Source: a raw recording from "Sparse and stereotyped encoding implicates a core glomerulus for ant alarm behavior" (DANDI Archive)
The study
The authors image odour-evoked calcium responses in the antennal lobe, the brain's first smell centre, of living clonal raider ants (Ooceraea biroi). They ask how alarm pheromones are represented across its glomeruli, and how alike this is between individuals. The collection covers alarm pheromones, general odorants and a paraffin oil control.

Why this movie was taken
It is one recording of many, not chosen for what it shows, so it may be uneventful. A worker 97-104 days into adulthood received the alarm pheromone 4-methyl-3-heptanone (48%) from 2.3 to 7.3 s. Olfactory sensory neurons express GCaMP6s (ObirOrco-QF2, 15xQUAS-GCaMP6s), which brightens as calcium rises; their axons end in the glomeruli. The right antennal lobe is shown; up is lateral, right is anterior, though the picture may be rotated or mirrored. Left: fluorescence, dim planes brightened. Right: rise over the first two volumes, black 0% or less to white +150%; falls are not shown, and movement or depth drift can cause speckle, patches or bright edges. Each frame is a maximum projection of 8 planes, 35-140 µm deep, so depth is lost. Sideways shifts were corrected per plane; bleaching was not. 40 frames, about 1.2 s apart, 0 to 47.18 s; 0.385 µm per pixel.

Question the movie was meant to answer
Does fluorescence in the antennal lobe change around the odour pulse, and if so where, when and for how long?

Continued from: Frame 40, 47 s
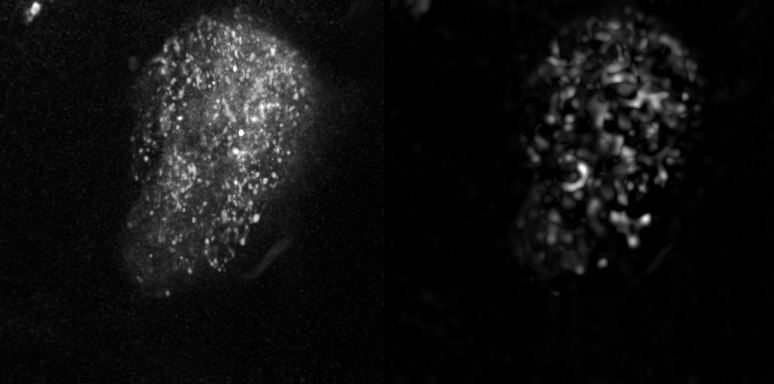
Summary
Olfactory sensory neurons carry odour signals from the antenna to glomeruli in the antennal lobe, where calcium entering their terminals triggers transmitter release. GCaMP6s here reports that input. At 0 to 1 s the lobe was at rest, with dense puncta and a few bright terminal clusters. At 2 s, just after odour onset, one anterior cluster had dimmed and a posteromedial spot began to rise; it reached about 90% at 3.6 s and held there. An anterior site rose from about 5 s, reached 60% as the pulse ended and 75% by 10 s, and later showed two parts around a cleft (18 s). Both sites outlasted the odour. From about 16 s, terminals rearranged repeatedly and specks, bands and crescents came and went, probably because the brain moved in depth. The anterior site faded between 25 and 35 s, with brief returns of its posteromedial part at 30 to 31, 41 to 42 and 46 to 47 s, mostly when the lobe was displaced. The posteromedial spot persisted, apart from dips mostly during movement, until it broke up at 47 s.

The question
The movie answers this in part. Fluorescence rises around the pulse at two compact places, and most of the lobe shows no strong, coherent response then. The posteromedial spot was silent in both volumes before the odour, rises within about 1.3 s of onset and stays at roughly 65 to 90% to about 45 s. The anterior site rises mostly during the pulse (5 to 7 s), stays high to about 25 s and is near baseline at 35 to 40 s, when the terminals again lie much as they did early. This fits sparse input from few receptor types, as reported for 4-methyl-3-heptanone in younger adults of this ant (PMC11265976). In another recording of the same ant with the same odour, a compact rise at a similar anterior place also outlasted the pulse, but the posteromedial spot could not be found there. Response size and glomerulus number are therefore unresolved, the odour origin of the posteromedial spot is unproven, and calcium falls cannot be judged from the rise map.

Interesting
1. The two candidate sites differ in timing. The posteromedial spot rises first and hardly decays, whereas the anterior site is slower and ends sooner. Receptors could differ in sensitivity or adaptation, or the posteromedial site could be spontaneously active and have started by chance. Confidence in the timing is moderate, in the cause low. Repeated pulses at several doses, with paraffin oil controls and depth-corrected volumes, would test this.

2. Terminal clusters bright at 0 s lose brightness at different times. One anterior cluster fades in the first 4 s, keeping its outline, and the posterior one declines smoothly from about 4 to 20 s; neither recovers. The rest of the lobe dims only about 5% over that period, so general bleaching is not enough. A fall in raised resting calcium seems at least as likely as displacement. In another recording of this ant, a cluster near the place of the anterior one brightened after the pulse and stayed bright to the end. A calcium-insensitive reference label and finer depth sampling would separate these.

3. Brain displacement becomes more prominent after the odour. Alarm pheromone might provoke muscle activity or arousal, but slight movement was probably present by 2 s, and another ant given a different alarm pheromone at only 0.75% showed comparable speckle from 2 s onward, so confidence is low. Filming the body while comparing alarm pheromone with paraffin oil would test this.

